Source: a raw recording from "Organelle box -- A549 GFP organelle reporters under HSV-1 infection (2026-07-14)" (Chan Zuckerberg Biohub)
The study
Live A549 human lung adenocarcinoma cells, each well carrying one GFP-tagged organelle marker, are left uninfected or infected with mCherry-tagged herpes simplex virus 1 (HSV-1) at MOI 3 and imaged on a spinning-disk confocal.

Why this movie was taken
It is one of 32 infected fields (wells C4, D4) filmed with this marker, alongside 18 uninfected fields (A4, B4), in a collection following organelles during infection. Nobody chose it for what it shows. It is an infected field in four panels: top left, GFP-tagged MAP1LC3B (autophagosome marker), maximum projection that may not span the cells' whole depth; top right, label-free phase, one plane; bottom left, the virus's mCherry, which fills infected cells, one plane; bottom right, Hoechst (DNA), one plane. Seven frames, at 0, 3, 6, 9, 12, 15 and 18 h after virus was added; 0.351 µm per pixel. Cells can move, divide or detach unseen between frames. Fluorescence is shown with gamma 0.7 and fixed contrast; the brightest parts can saturate. Bleaching, drift and focus are not corrected. Fields of one well may overlap.

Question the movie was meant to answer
Do the MAP1LC3B signal, cell shape, nuclei and viral mCherry change over 18 h after HSV-1 is added, and if so, when and in which cells?

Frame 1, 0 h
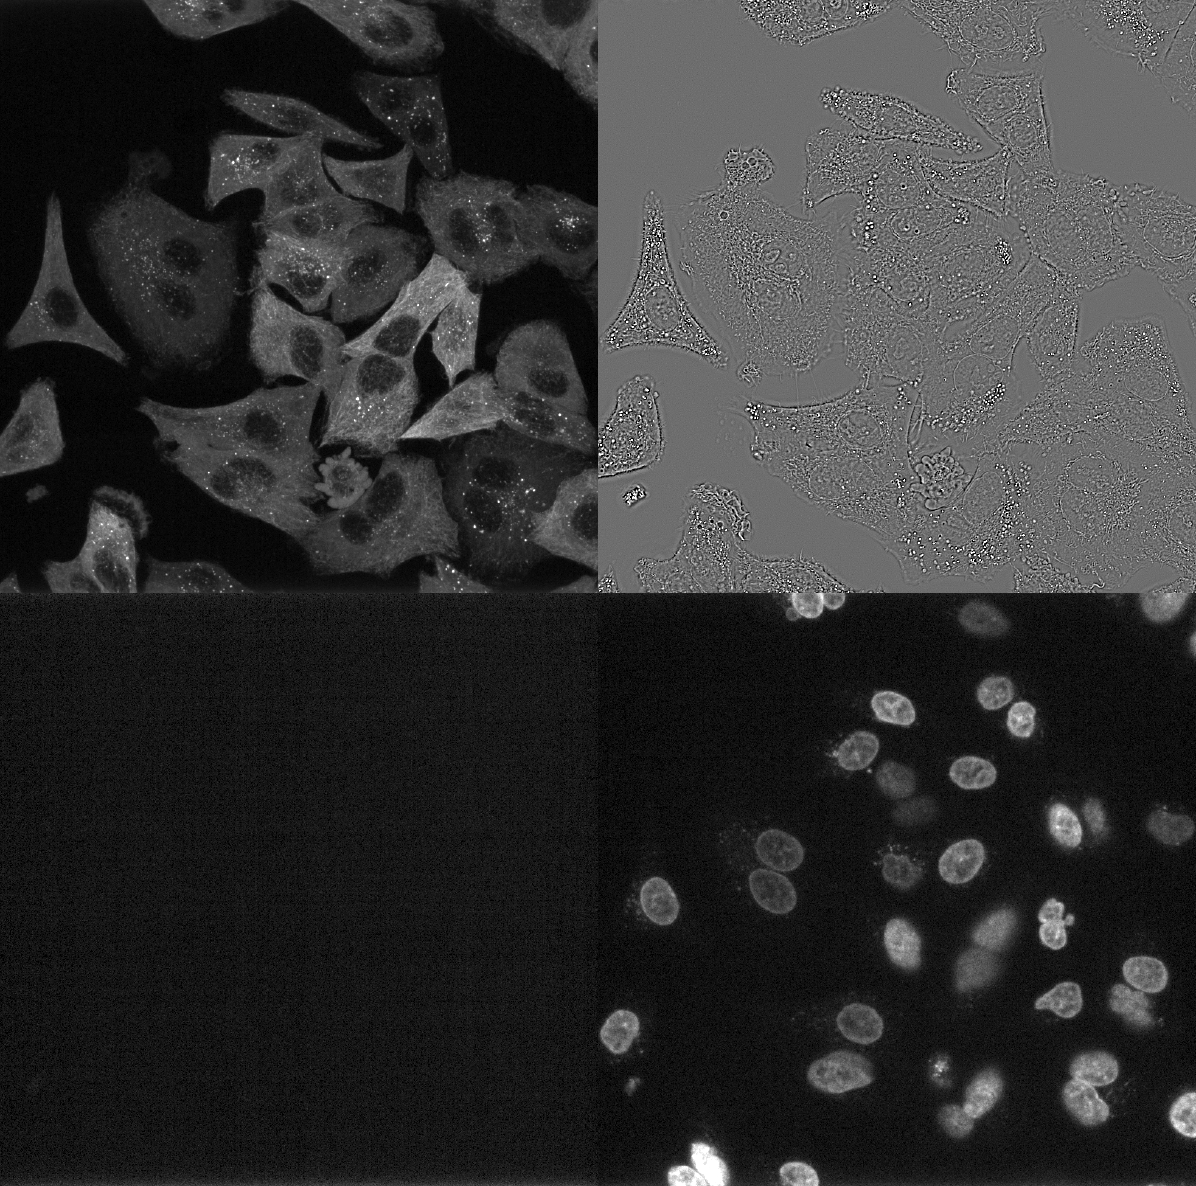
These A549 lung carcinoma cells are running basal autophagy before viral gene expression can be detected. MAP1LC3B normally sits as a soluble cytosolic pool; when a phagophore forms, the protein is conjugated to phosphatidylethanolamine on its membrane, concentrating into puncta that persist until lysosomes degrade the contents. Both pools are visible here: diffuse GFP fills the cytoplasm at levels that differ from cell to cell, nuclei are darker, and many cells carry bright puncta, often near the nucleus. Puncta alone cannot separate rapid formation from slow clearance.

HSV-1 delivers its genome to the nucleus, where it is transcribed and replicated. In other work, its ICP34.5 protein binds Beclin 1 and opposes autophagy, so infection could push puncta either way. No cell shows mCherry above background, as expected before the reporter has been made; this does not show which cells have taken up virus.

Most cells are spread and adherent, with oval, textured nuclei. Heterogeneity already exists: several cells appear binucleate, a few nuclei are lobed, and one shrunken, ruffled cell with fragmented-looking DNA in the lower cluster is probably dying. Such damage at time zero cannot be credited to viral replication, so later changes must be judged against this baseline.

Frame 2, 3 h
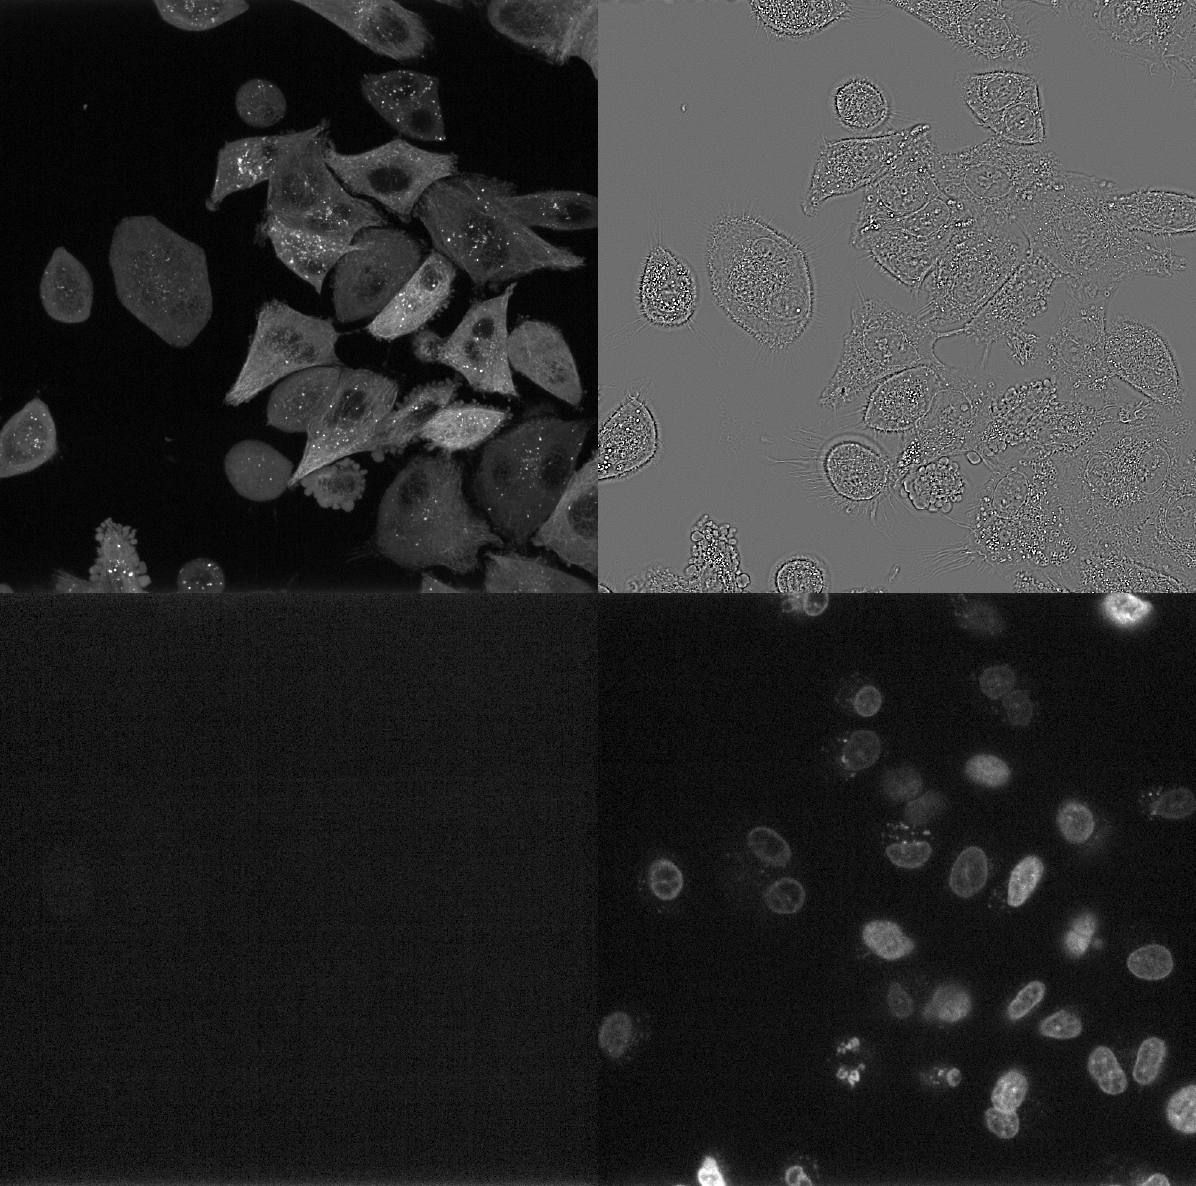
Several cells are pulling in their edges and rounding while others stay spread, so the response differs from cell to cell. The triangular cell left of the cluster has become a compact teardrop, covering less than half its former area, the large binucleate cell has shrunk to a smooth-edged polygon, and the spindle-shaped cell above the cluster is probably the one now nearly spherical. In uninfected fields of the same experiment cells spread further over these hours, so adding virus, rather than handling or ordinary motility, is the likelier cause. The teardrop shows mCherry just above background and the binucleate cell a fainter trace, probably the first viral gene expression here.

In the binucleate cell, MAP1LC3B puncta become sparser and the nuclei are no longer dark. Cell thickening can explain the latter in projection; fewer puncta could mean less formation or faster clearance. Its nuclei shrink with the cell, and their Hoechst already begins to draw into a rim. Many neighbours keep their puncta, so there is no uniform autophagy response.

A smooth round cell at the cluster's lower edge trails retraction fibres and holds two separate groups of DNA clumps, probably a disordered mitosis, though nuclear fragmentation is possible. The cell already dying at 0 h is still blebbed, and another now blebs near the lower left.

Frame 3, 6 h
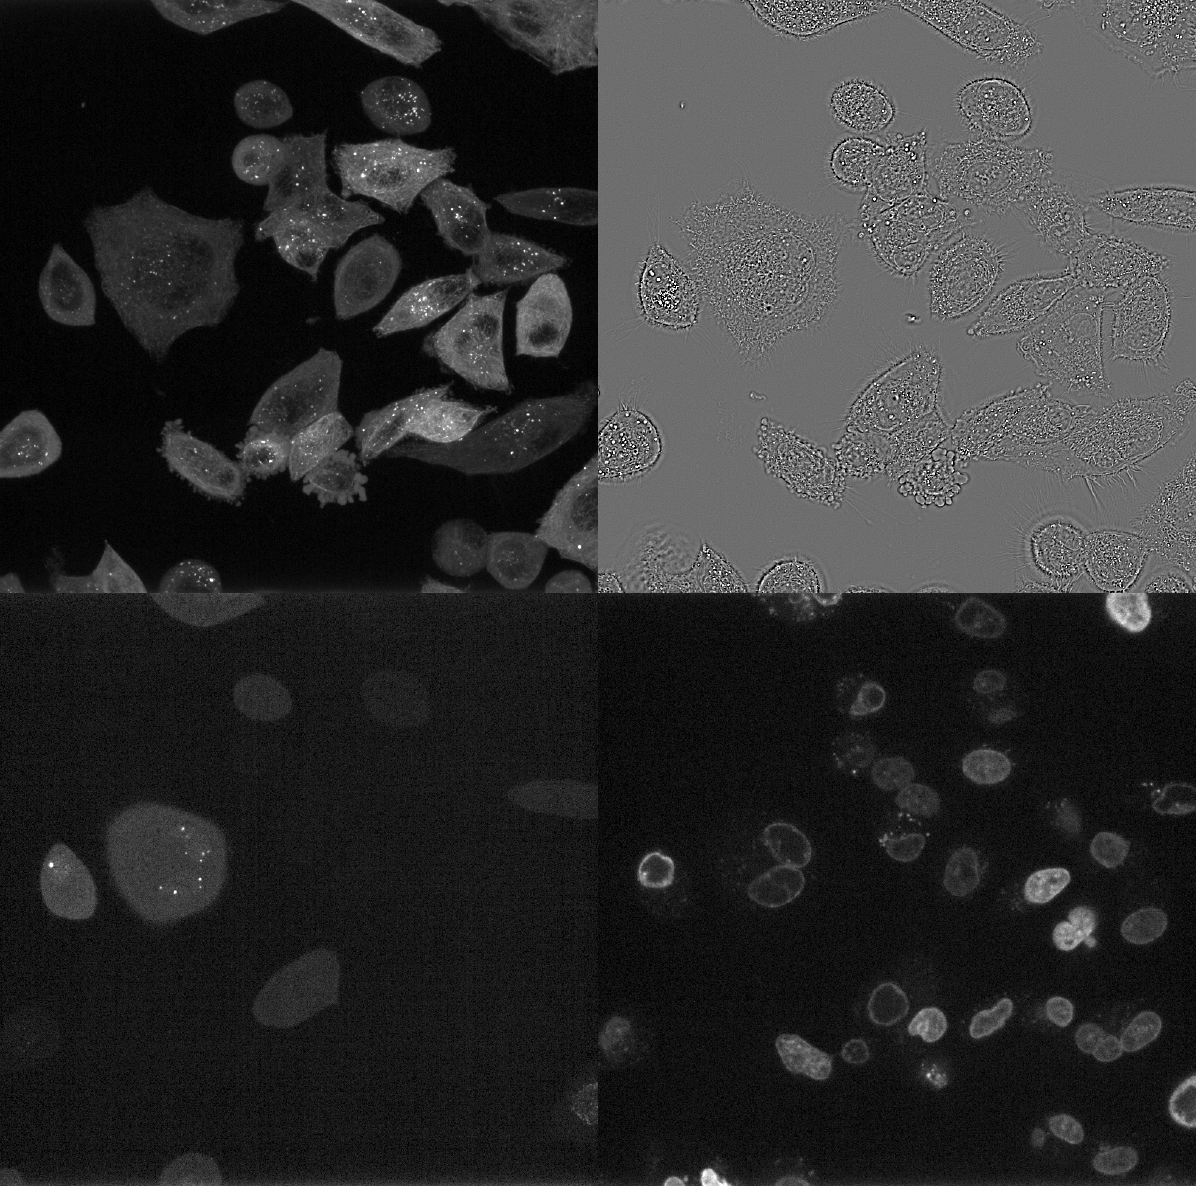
Viral gene expression is now established in a subset of cells, and their nuclei are being reorganised at the same time. The teardrop cell, the large binucleate cell, a tapered cell in the lower cluster and the near-spherical cell above the cluster all show mCherry, with fainter signal in several others. Their Hoechst has drawn into a rim around a dim centre. In other work, coalescing HSV-1 replication compartments push chromatin to the nuclear edge from about 4 h (PMC6832731, Vero cells), which probably explains this. A small blebbed cell in the lower cluster has a rim without clear mCherry, so the rim may precede detectable reporter.

The binucleate cell has spread again and its nuclei have regained their 0 h size, so its contraction at 3 h was reversible and should not be read as lasting cytopathic rounding. Its mCherry spots lie over the two nuclei, suggesting reporter in nuclear assemblies.

MAP1LC3B does not track infection simply: the binucleate cell has small, dim puncta and the teardrop few, but the near-spherical cell has gained some. The star-shaped cell, without detectable mCherry, has gained many, so stress or infection not yet reported could contribute.

Where the round cell with divided DNA lay, two blebbed cells now sit side by side, one with a bilobed nucleus and one with a small nucleus: probably unequal daughters of that mitosis.

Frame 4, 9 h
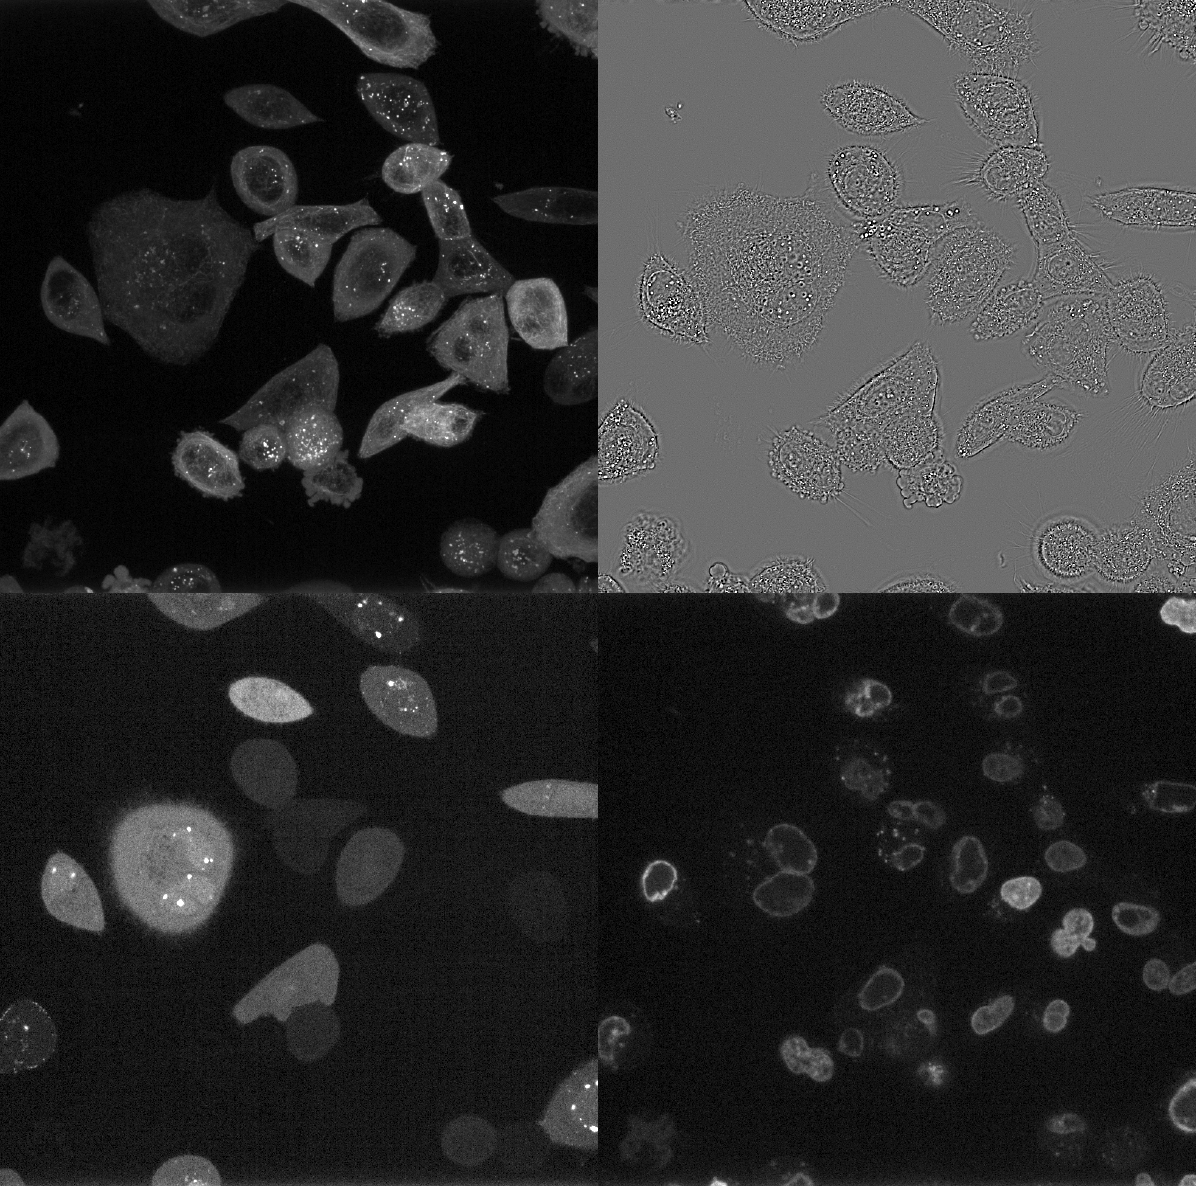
HSV-1 gene expression is now rising in cells that were positive at 6 h and appearing in others, so infection is asynchronous. The large binucleate cell and the formerly near-spherical cell above the cluster have brightened most, while several cluster cells show only faint mCherry. Different starting doses or entry times could explain the lag; this early, spread from neighbours is less likely. Rim-like Hoechst now also marks the oval cell in the cluster, consistent with growing replication compartments.

MAP1LC3B does not scale with reporter: a cell in the lower cluster has rounded and filled with bright puncta at low mCherry, as has one of the paired round cells, while the brightest spindle-shaped cell has few. Autophagosomes may accumulate early and then be suppressed by viral proteins, but rounding also stacks puncta in projection, and flux is unmeasured.

That spindle-shaped cell was near-spherical at 6 h, so its rounding too was reversible. The star-shaped cell has contracted without detectable mCherry, so shape change alone does not report viral expression.

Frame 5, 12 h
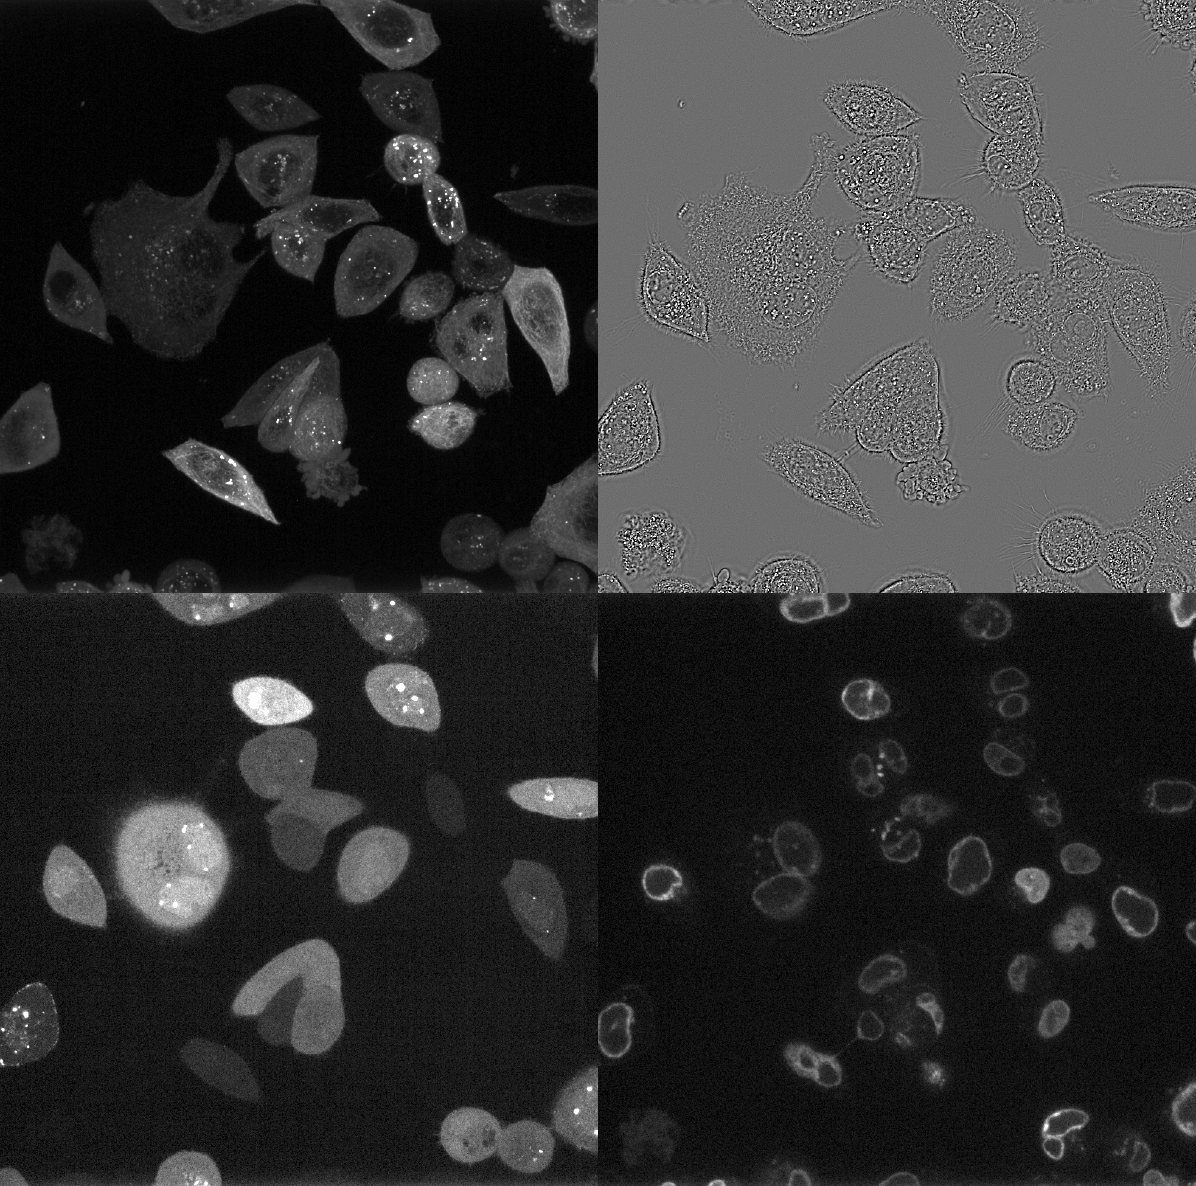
HSV-1 expression is strengthening in most positive cells and reaching new ones, while MAP1LC3B puncta decline in several of them. mCherry is now clear in the bottom paired round cells and detectable in the cell left of the lower cluster, whose lobed nuclei have gained dim centres, consistent with growing replication compartments.

A thin Hoechst strand, about 11 µm long, now joins that cell's nucleus to the nucleus of the narrow cell in the lower cluster, inside a thin bridge of cytoplasm. This is a chromatin bridge, so the two are probably daughters of the round cell seen at 3 h, whose chromosomes failed to part fully. Both turn mCherry-positive, so infection is proceeding in the products of a faulty division.

One paired cell and the rounded lower-cluster cell lost many bright puncta as mCherry rose, supporting early accumulation followed by loss. Viral suppression of autophagosome formation is one explanation; faster clearance, host shutoff or bleaching could contribute. Low-mCherry cells in the upper chain keep bright puncta, arguing against bleaching alone.

mCherry has concentrated to about 1.5 times cytoplasmic level over both nuclei of the binucleate cell, so nuclear reporter accumulation is probable.

The newly positive cell left of the cluster has elongated, whereas two cells right of it have rounded without detectable mCherry, so shape still does not track expression.

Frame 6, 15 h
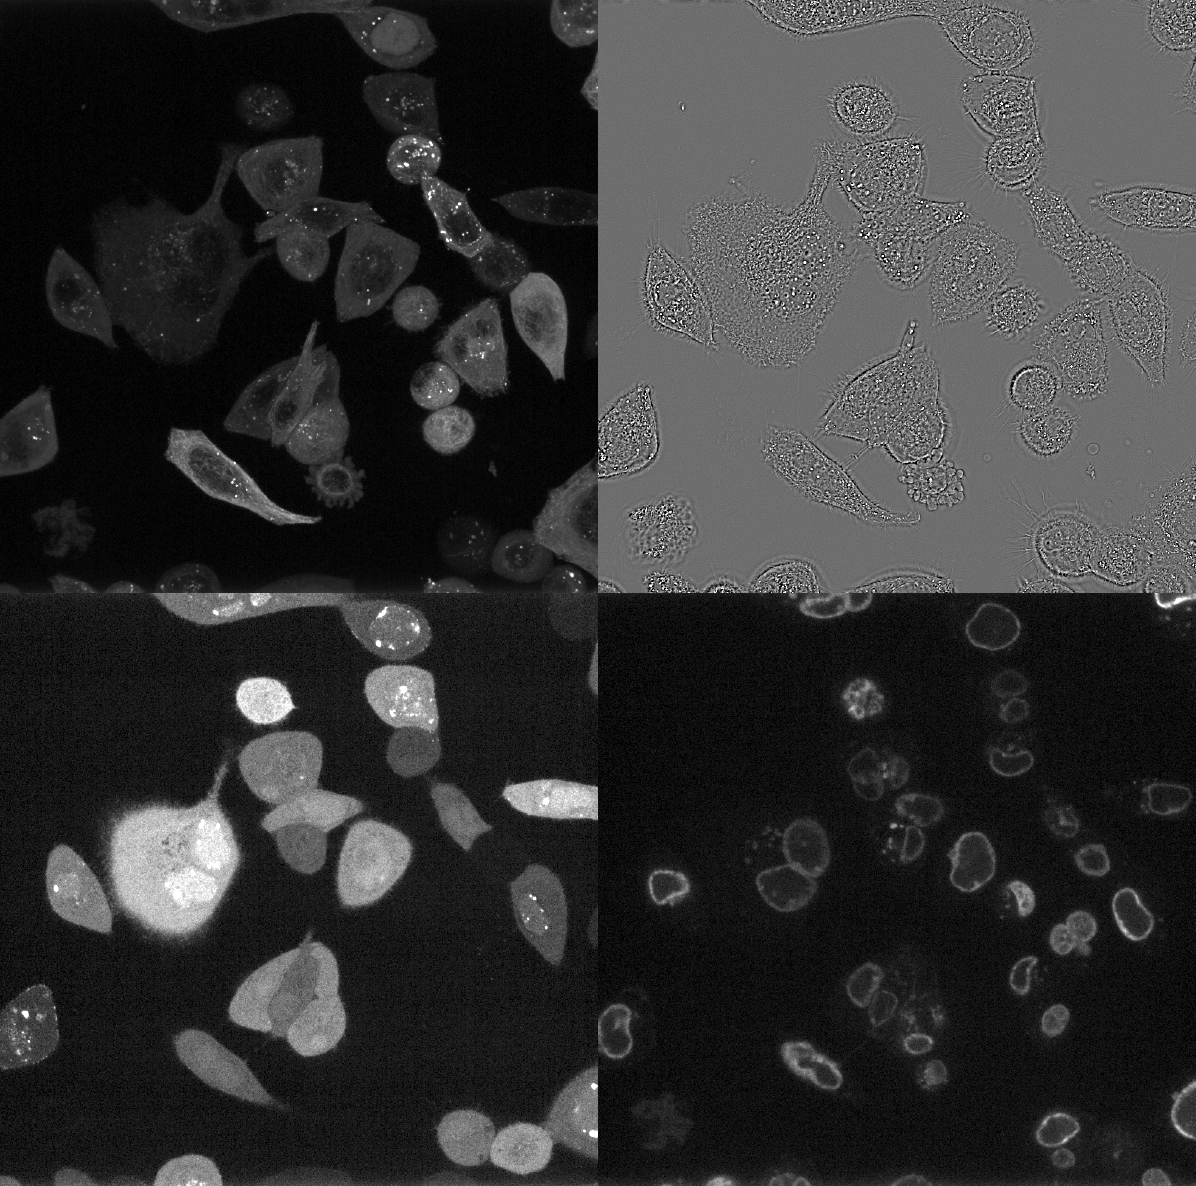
MAP1LC3B-GFP has moved into the nucleus of one infected cell. In the cell at the top, GFP over the nucleus was about a third of cytoplasmic level at 12 h and is now nearly twice it: the nuclear signal more than doubles while the cytoplasmic signal halves. Redistribution of soluble protein is the simplest reading, though projection through a thick nucleus could add to it. Its Hoechst has become a smooth rim and it has more mCherry foci. GFP-LC3 is known to occupy the nucleus in other cells, probably held in large complexes (PMC2843706), so altered nuclear binding or a changed nuclear barrier could produce the shift.

Elsewhere infection advances asynchronously. The round cell in the upper chain turns mCherry-positive with crescent-shaped chromatin, and its elongated neighbour brightens; both keep bright MAP1LC3B puncta, fitting accumulation early in detectable expression. The chain's next cell has only a trace of mCherry but already a chromatin rim, so nuclear remodelling can precede clear reporter.

The spindle-shaped cell above the cluster, the brightest reporter cell at 12 h, has rounded again and its diffuse GFP has dropped. Its Hoechst looks clumped and mCherry no longer concentrates over the nucleus, but a grazing optical section through rim chromatin would look the same, so death is not shown.

The small cell right of the cluster is round and ruffled with at most a trace of mCherry, so damage need not follow strong reporter expression.

